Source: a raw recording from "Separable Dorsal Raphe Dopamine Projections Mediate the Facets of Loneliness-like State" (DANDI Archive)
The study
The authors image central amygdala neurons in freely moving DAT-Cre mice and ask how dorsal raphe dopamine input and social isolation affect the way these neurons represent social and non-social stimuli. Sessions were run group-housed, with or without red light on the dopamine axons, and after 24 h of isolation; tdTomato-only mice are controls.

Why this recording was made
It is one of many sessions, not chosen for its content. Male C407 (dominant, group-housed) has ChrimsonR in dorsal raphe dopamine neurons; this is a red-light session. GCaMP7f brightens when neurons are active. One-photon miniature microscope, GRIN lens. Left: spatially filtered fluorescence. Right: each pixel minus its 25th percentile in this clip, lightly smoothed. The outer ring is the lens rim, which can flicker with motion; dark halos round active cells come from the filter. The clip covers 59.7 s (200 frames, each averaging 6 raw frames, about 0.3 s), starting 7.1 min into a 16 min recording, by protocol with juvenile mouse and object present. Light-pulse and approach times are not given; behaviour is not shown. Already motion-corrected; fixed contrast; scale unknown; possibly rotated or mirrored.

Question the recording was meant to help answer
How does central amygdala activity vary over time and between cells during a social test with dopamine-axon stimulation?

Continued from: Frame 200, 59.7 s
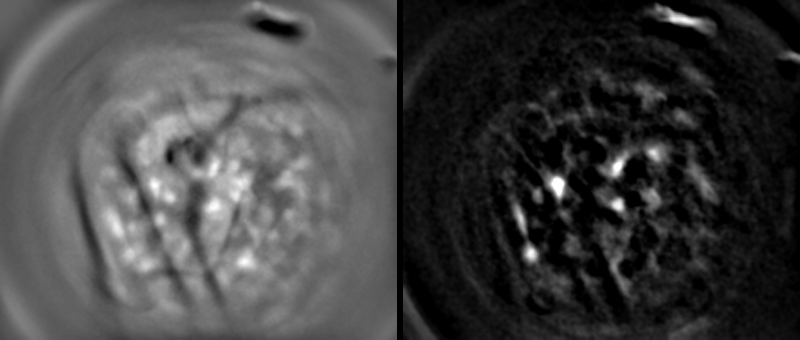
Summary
Central amygdala neurons, mostly GABAergic, inhibit one another and send outputs that shape arousal, approach and avoidance. In slices about 29% of tested pairs are connected, mostly one-way (PMC5364643). Dopamine from dorsal raphe axons may tune their firing, and the same axons release glutamate onto many central amygdala neurons (PMC4752823). Here a small, changing subset carried the visible calcium rises. A central neuron led at 0–4 s, then faded as a neighbour joined by about 5 s. From 7 to 24 s, activity moved to a side neuron, cells around it and a cluster between the long vessels. A different central pair, just below the first neuron, took over by 26.4 s, and the original leader returned beside it from 28.8 s. One vessel-side neuron appeared at about 31 s and outlasted them, dipping near 41 s and holding at about 60% of its peak from 51 s until a late rise. Several cells fired at least twice, 15–40 s apart, so the turnover reuses a common pool. At 57–59.7 s one long-vessel neuron was strongly active. Even brief events took about 2–3 s to halve, so slow decay alone does not show that firing tapered. Tissue movement made several rises uncertain, notably around 12, 24, 51 and 57–59.7 s.

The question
Partly. The movie shows clearly that activity varies over time and between cells: the active sets differ at 0.0, 12.3, 26.4 and 50.7 s. Some neurons fire in short bursts and others for many seconds. Distant onsets sometimes nearly coincide, as near 7, 13 and 22 s, so some cells may share input. No secure population-wide excitation appears; the broad brightening after 57 s comes with a tissue shift.

It does not show what dopamine axons or the juvenile contribute. Sparse, changing activity also occurs in a clip from this mouse without light and in one from a tdTomato-only mouse under the red-light protocol, so that pattern cannot be credited to the light. Without light-pulse and approach times, neither an effect nor its absence can be inferred. Baseline subtraction also hides steady firing, and slow modulation could be missed within a minute.

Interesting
1. One central neuron stayed raised for about 28 s (31–59.7 s) while neighbours came and went. It could hold a lasting state signal or have intrinsic persistent firing. I am fairly sure of sustained calcium, less sure of continuous spiking. Test with unclipped traces, behaviour alignment and slice recordings of the same cell type.

2. Cells came back in new company. The first leader was active at 0–10 and 30–40 s, a long-vessel cell at 14–20 and 43–49 s, and a side cell at 15–17 and 53 s, the last without its earlier neighbour. This suggests a recurring pool with flexible partners, driven by separate inputs or local inhibition. Confidence is high for reuse and low for mechanism. Test with source-separated traces over the whole session, time-shuffled controls and local GABA blockade.

3. Vessels darkened around 12.3 and 24 s, by only a few percent. Dilation could reflect arousal or local activity, but movement is likelier, and a similar dark band crosses the field without light, so confidence is low. Test with vessel-diameter tracking, a calcium-independent fluorophore and an accelerometer.

